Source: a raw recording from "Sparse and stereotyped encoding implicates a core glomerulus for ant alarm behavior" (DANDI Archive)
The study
The authors image odour-evoked calcium signals in the antennal lobe of living clonal raider ants (Ooceraea biroi), giving alarm pheromones, general odorants or paraffin oil (negative control), to ask how alarm pheromones are represented across glomeruli and how alike this is between individuals.

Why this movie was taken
It is one of many recordings, from the general odorant experiment, and was not chosen for what it shows. A 60-day-old worker (clonal line B; ie1-DsRed, ObirOrco-QF2, 15xQUAS-GCaMP6s) received 48% propionic acid from 2.3 to 7.3 s. GCaMP6s is in olfactory sensory neuron axons and brightens as calcium rises. Right antennal lobe; up is lateral, right anterior, but the picture may be rotated or mirrored. Left panel: fluorescence, dim planes brightened. Right panel: largest dF/F among the planes against the first two volumes, black 0% or less, white +224%; falls are not shown, and movement or depth drift can cause speckle, patches or bright edges. Maximum projection of 8 of 33 planes (35-140 µm deep, 15 µm apart), so depth is lost; sideways movement corrected per plane. 40 volumes, about 1.2 s apart, 0 to 47.18 s; 0.385 µm per pixel.

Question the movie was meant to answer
Does fluorescence in the antennal lobe change around the propionic acid stimulus and, if so, where, when and for how long?

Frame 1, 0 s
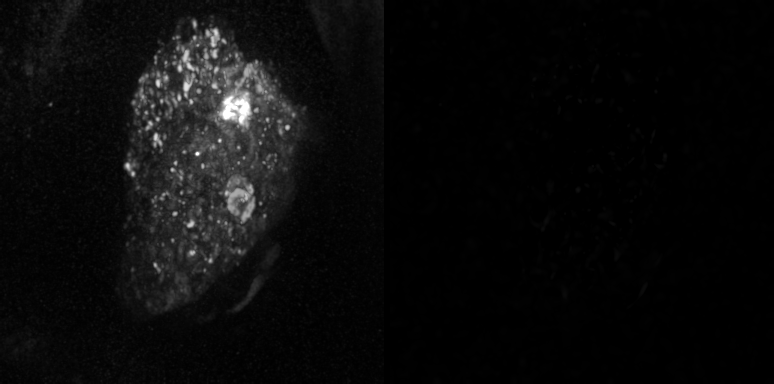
The antennal lobe is the ant's first olfactory relay. Olfactory sensory neurons in the antenna send axons here, where they release transmitter onto projection neurons and local interneurons within glomeruli. In insects generally, neurons sharing a receptor converge on the same glomerulus, so an odour's identity is carried by which glomeruli become active; clonal raider ants have about 500. Receptor currents trigger spikes that open calcium channels in the axon terminals, and GCaMP6s there reports presynaptic input, not projection-neuron output. Propionic acid will test which Orco-expressing inputs respond. In flies, many acids are sensed through ionotropic receptors in neurons that may lack Orco, so a sparse response here would not mean the ant fails to smell it.

The lobe is now in its pre-odour state. Resting GCaMP6s fills the neuropil unevenly: one compact structure is very bright and another forms a ring, probably glomeruli with dense terminals, high indicator or raised resting calcium, which brightness alone cannot separate. The many puncta, densest toward the nominally lateral end, may be axon bundles, varicosities or autofluorescent granules. The dF/F map is almost empty, as expected because this volume helps define its own baseline, so it does not prove that the axons are silent.

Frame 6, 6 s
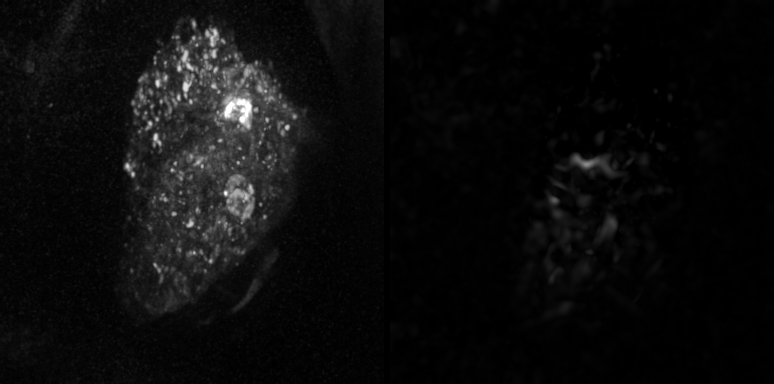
About four seconds into the interval of odour delivery, the brain most likely shifts in depth, and this movement outweighs any clear input response. Through the first volumes after onset the axon terminals keep their pattern. Small spots along the nominally anterior margin reach roughly 50-65% dF/F at 4-5 s, but their puncta were already brightening before the acid arrived and lose the gain at 6 s, so slow drift explains them better than calcium entry. In other ants of this line imaged the same way, clear responses began no earlier than about 6-7 s.

At 6 s, within one volume, the very bright glomerulus turns from a clump into a hollow outline and dims, the ring-shaped one is partly redrawn, and a bright central punctum shifts medially by about 4 µm. That displaced punctum accounts for the brightest part of the new central dF/F arc. Calcium can change brightness but should not move a terminal, so a different optical section is probably being sampled. Real calcium entry could be hidden among the fainter streaks medial to it. The shift could come from muscle contraction or haemolymph pumping, perhaps prompted by the acid; one trial cannot tell.

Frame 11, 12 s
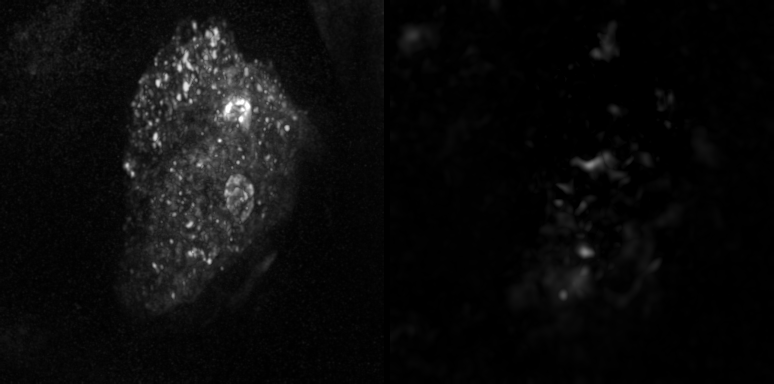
The brain rocks beneath the objective on top of a lasting change of section, and the axon terminals show one weak candidate response. The central dF/F arc is present at 6 and 8 s, gone at 7 and 10 s, strongest at 11 s and still there at 12 s. It switches on whenever the bright central punctum sits about 4 µm more medially and off when it returns, so it marks one varicosity being displaced, not calcium pulsing. The very bright glomerulus, by contrast, stays hollow throughout, so not all of the 6 s shift was reversed.

The lobe also dims by about a tenth between 5 and 12 s, and the very bright and ring-shaped glomeruli by roughly a quarter. The dF/F map hides this fall. Terminals leaving the planes could cause it, but so could suppressed firing; propionic acid slightly lowered calcium in two glomeruli of young ants (PMC11265976).

A small medial spot appears at 7 s, near odour offset, and flickers but persists to 12 s. It could be delayed calcium entry in one glomerulus, although a strap outside the lobe brightens at the same time, so drift is at least as likely. No broad recruitment of Orco inputs is evident.

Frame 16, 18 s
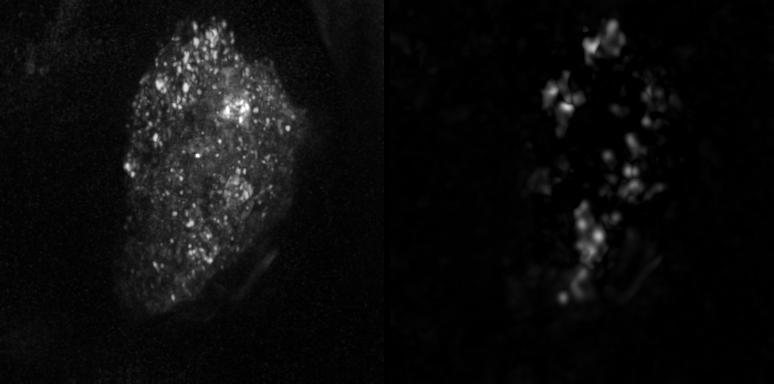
New axon terminals brighten nearly 10 s after propionic acid ended, and drift and a slow odour response are hard to separate here. The lateral-tip patch has been building since about 7 s. Another patch along the nominally posterior-lateral margin is first clear at 15 s and climbs steadily to 18 s, through both states of the fast rocking. At 17 s, within one volume, the central arc vanishes as its punctum returns to its lateral position, while separate patches appear in the nominally anterior and medial neuropil.

Over the same volumes the ring-shaped glomerulus dims by about a third from its start and loses its crisp outline, the very bright one is redrawn, and new puncta appear. That favours axon terminals entering and leaving the imaged planes.

Timing alone does not exclude calcium, because in two other workers given this acid compact glomerular signals first appeared about 7-13 s into the recording and lasted more than 15 s. The posterior-lateral patch is therefore a candidate, but a second propionic acid trial in this same ant shows no comparable rise there. The small medial spot nearly disappears at 13 s and returns at 15 s, so it is a weaker candidate for a response.

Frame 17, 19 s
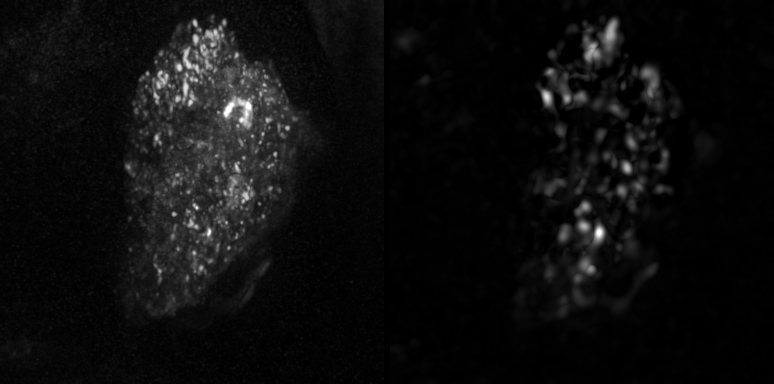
The brain has moved abruptly, in the largest single step so far. Within one volume, nearly 12 s after propionic acid ended, the very bright glomerulus changes from a clump to an open arch, much like the hollow outline it took at 6 s, while the ring-shaped one breaks into puncta. In honeybees, sensory axons are described as ending mainly in a glomerulus's outer rind, and this ant's probably do too, so a cut through its middle looks hollow and one near its cap looks filled; a depth change could probably produce this switch without any change in firing.

Fine dF/F speckle now spreads across most of the lobe, and the strap outside it also changes shape and brightens, pointing to tissue displacement. The posterior-lateral patch, which had climbed smoothly to 18 s, loses most of the signal at its core in this same volume and is redrawn, so part of it may simply have left the plane. Patches at the lateral tip and medial neuropil persist but are reshaped; calcium entry there remains possible but unproven.

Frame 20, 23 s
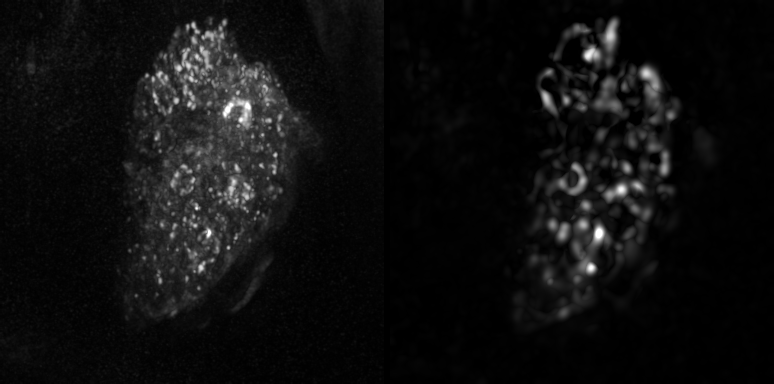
The lobe now seems to hold nearly the same new depth, with slow residual drift, while glomeruli that were out of section come into view. The very bright glomerulus stays an open arch from 19 to 23 s, so my rejection of settling at 19 s was too quick: the tissue may be coming to rest after that jump.

In the central-posterior neuropil, a crescent of higher dF/F appears at 21 s and closes towards a ring by 23 s, as a ring of puncta emerges in the fluorescence. Sensory axon terminals around a glomerulus's rind would look like this as its middle enters a plane. Calcium entering those terminals could also draw a ring, but this one begins about 13 s after propionic acid ended, and curved outlines also sharpen at the lateral tip and posterior-lateral margin. That favours changed sampling over a delayed odour response, though spontaneous activity in one glomerulus remains possible.

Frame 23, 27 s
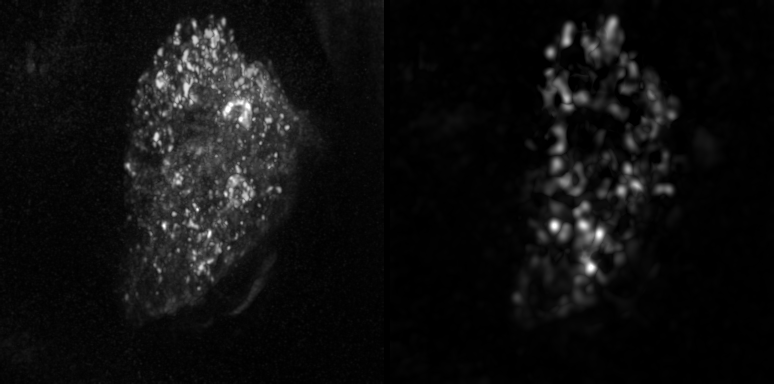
The lobe is still moving through the imaged planes, so my 23 s view that it was holding nearly the same depth was premature. The central-posterior ring keeps its dF/F outline to 25 s. Just lateral to it, near the posterior margin, a dF/F crescent appears at 24 s, and a second ring of puncta is clear in the fluorescence by 25 s, as if a neighbouring glomerular rind were entering the plane.

At 27 s, within one volume, the lobe steps part-way back toward the section it held before 19 s. The central-posterior ring breaks into a looser cluster, the anterior-lateral dF/F patch fades, the posterior-lateral patch regains strength at the place where it stood at 18 s, and the lobe-wide pattern resembles the start of the recording more closely. Signals that switch together with the section in this way report sampling more than firing. The very bright arch barely changes, however, so the tissue is probably tilting or deforming unevenly.

A medial spot strengthens at 23-24 s, with a matching punctum, and remains visible but weaker to 27 s. Calcium entry into that axon terminal is possible, but a varicosity drifting into view is more likely.

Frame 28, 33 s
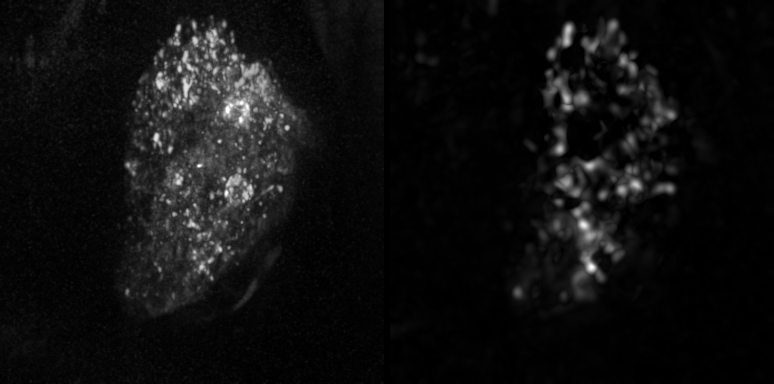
The lobe keeps nearly the same section until about 31 s and then shifts again, and no axon population shows a response that can be tied to propionic acid, which ended more than 20 s ago. The very bright glomerulus keeps its arch until 31 s, then dims and becomes a more closed, punctate ring at 33 s. Over the interval, the formerly ring-shaped glomerulus gathers from loose puncta into a rounder cluster. Two medial dF/F spots fade along with their puncta, one mostly between 28 and 29 s and the other more gradually, while a neighbouring spot stays bright; varicosities leaving the planes could explain this as well as falling calcium.

At 31 s, and more strongly at 33 s, a dF/F band crosses the central neuropil around a bright punctum. This is the same site, and the same medial displacement of a varicosity by about 4 µm, as the arc of 6-16 s, so the fast rocking has resumed and calcium entry need not be invoked.

The diffuse neuropil anterior-lateral to the very bright glomerulus meanwhile brightens slowly, from near its starting level to about 15% above it. Its smooth spread could reflect a slow calcium rise in many fine terminals, but a denser region sliding into the planes is as likely.

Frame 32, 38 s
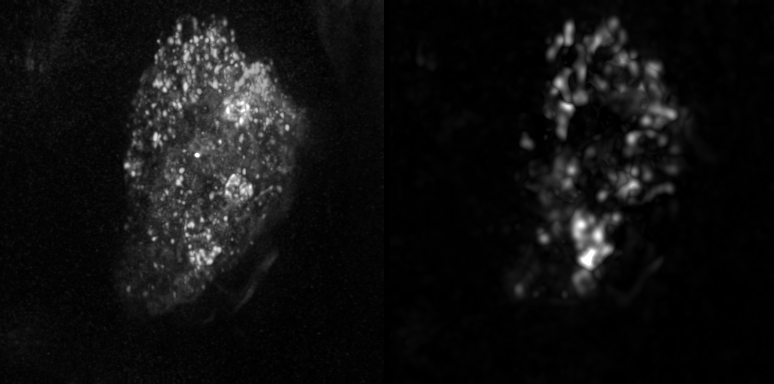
One medial glomerulus is probably coming into the imaged planes while the brain continues to rock. A medial dF/F patch jumps in strength between 33 and 34 s, gains most of its height by 35 s and changes little more to 38 s, when it is one of the strongest signals so far. In the fluorescence, loose puncta there gather into a cup-shaped outline, as expected if axon terminals in a glomerular rind enter a plane. It lies where the small medial spot flickered at 7-12 s, so the two may belong to one glomerulus. Spontaneous or prolonged calcium entry could contribute, but a steep rise about 27 s after propionic acid ended makes a direct odour response unlikely.

The central band is gone at 34 s, back at 35 s and gone again at 36 and 38 s, and each time its bright punctum switches between the medial and lateral positions. That supports reading the band as displacement. The formerly ring-shaped glomerulus also regains a crisp outline, so its terminals were probably out of section rather than silenced. The diffuse anterior-lateral neuropil goes on brightening slowly, to about 30% above its starting level.

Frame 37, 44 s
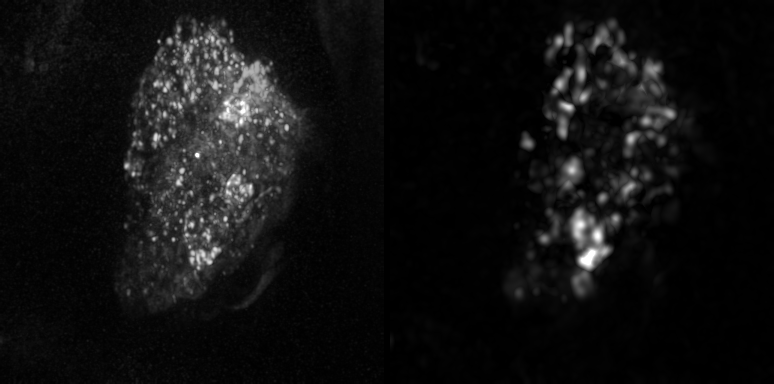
The axon terminals hold an almost steady pattern for these six seconds, so the lobe is probably resting near one depth with only small movements left. The strong medial dF/F patch neither grows nor decays, and its cup of puncta persists. Calcium alone would need firing to be sustained, because GCaMP6s signals usually fall within a few seconds once it stops. Such lasting input is possible: in other ants of this line, glomeruli that responded to an odour stayed bright for more than 15 s. Yet those built up soon after the odour, so a glomerular rind now sitting in the imaged planes explains this plateau more simply.

The very bright glomerulus changes gradually from a ring to a more filled cluster, and a posterior-central dF/F patch tightens slightly, both compatible with small depth changes.

The strap outside the lobe loses its dF/F at 41 s, partly regains it at 42 s and is reshaped by 44 s while most glomeruli barely change. It can therefore move separately, so my earlier use of it as evidence for whole-brain displacement was too strong. Nothing here, more than 30 s after propionic acid ended, indicates a new odour-linked input.

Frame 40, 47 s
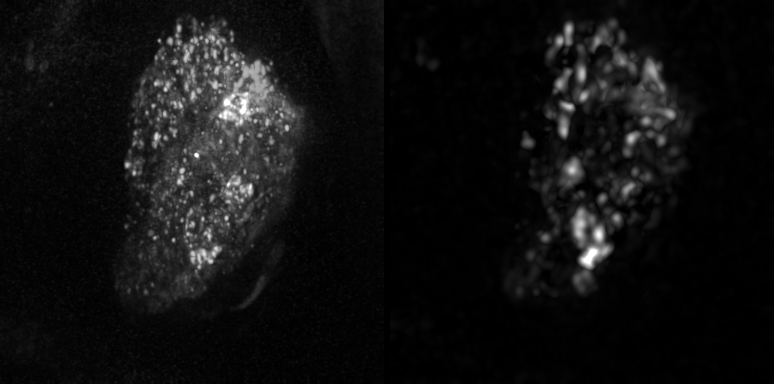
The axon terminals end the recording in nearly the pattern they held at 44 s, with no new input that can be linked to propionic acid. The strong medial dF/F patch is almost unchanged, so its plateau has now lasted about twelve seconds, which further favours a glomerulus resting in the imaged planes over a brief burst of calcium entry.

The changes are small and local. Near the anterior margin, a thin curved process and its dF/F streak fade by 46 s, while diffuse dF/F beside the very bright glomerulus spreads slightly and that glomerulus brightens a little. Slight tilting could do both; a weak spontaneous calcium rise there cannot be excluded.

Across the trial, dF/F did change, but mostly long after the odour and alongside redrawn anatomy. The early lobe-wide dimming has reversed, leaving the lobe about a tenth brighter than at the start, so bleaching does not dominate. No convincing Orco-input response emerges, yet movement could have hidden one. Propionic acid does activate at least one Orco-expressing input in this species (PMC11265976). Suppression is not displayed in dF/F, and Orco-independent acid sensing would probably be missed.

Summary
Olfactory sensory neurons carry odour information from the antenna into antennal lobe glomeruli, where GCaMP6s in their terminals reports calcium entry before transmission to projection neurons and interneurons. At rest (0 s), one glomerulus was very bright, another formed a ring, and puncta were dense laterally. During propionic acid (2.3-7.3 s), no glomerulus brightened strongly; at 6 s several structures were redrawn together, probably because the brain moved. A central dF/F arc that came and went from 6 to 16 s, and again at 31-35 s, was one bright varicosity shifting by about 4 µm. From 5 to 13 s the lobe dimmed by about a tenth. Patches built up by 18 s, notably at the posterior-lateral margin. At 19 s, in the largest step, the very bright glomerulus opened into an arch, which lasted until about 31 s while neighbouring rings of puncta emerged (21-25 s); a step at 27 s partly reversed this. A strong medial patch rose at 34-35 s as its puncta formed a cup, then held to 47 s. Terminals shifting through the imaged planes explain most of this; calcium entry may contribute.

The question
The movie answers this only partly. Fluorescence did change, but I found no convincing propionic acid response in any glomerulus. During the odour, anterior-margin spots at 4-5 s had begun rising before the acid, and the arc at 6 s was a displaced varicosity. Two candidates remain: a medial spot from 7 s, which flickered with the rocking, and a posterior-lateral patch that climbed from 15 to 18 s, then dropped with the 19 s step and returned at 27 s. Late timing alone does not rule them out, because two other workers given this acid showed compact, lasting signals first appearing about 7-13 s into the recording. In a second acid trial in this ant a spot appeared at the medial site, with a similar shift of the brain, but the posterior-lateral site did not brighten. The largest increases came later (23 and 35-47 s), alongside changed outlines, which favours movement. A weak response could be hidden, the dimming may include suppression that dF/F does not show, and inputs lacking Orco would probably be missed.

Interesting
1. The very bright glomerulus alternates between filled (0 s, nearly so at 18 s) and hollow (6-16 s and 19-31 s). Its sensory terminals may occupy an outer rind, leaving the core to other neurites. Moderately sure; a fine-step stack with synaptic and projection-neuron labels would test this. Its unusual resting brightness could reflect dense terminals, more indicator or raised calcium; an anatomical reference label and calcium-independent excitation could help separate these.

2. The first large displacement came at 6 s, during the odour, and a second acid trial in this ant jumped in the same volume, whereas an isopropanol trial was displaced most at about 7-8 s. Two other workers given the acid showed no such jump then. The odour or its airflow may provoke muscle contraction or altered haemolymph pumping in this animal, but the step at 19 s shows that movement also occurs without odour. Low to moderate confidence; paraffin oil trials with muscle or heart recording would test it.

3. The lobe dimmed from odour delivery to about 13 s and later recovered, so bleaching is not the main cause. Terminals leaving the planes or suppressed spontaneous firing could both do this; young ants showed small propionic acid-evoked falls in two glomeruli (PMC11265976). Low confidence in suppression; a calcium-insensitive reference channel would separate them.

4. The medial dF/F patch holds for about twelve seconds. It probably marks a glomerulus resting in the planes, but sustained sensory firing could produce it. Low confidence in firing; odour-free imaging with a calcium-insensitive reference, before and after cutting the antennal nerve, would distinguish them.

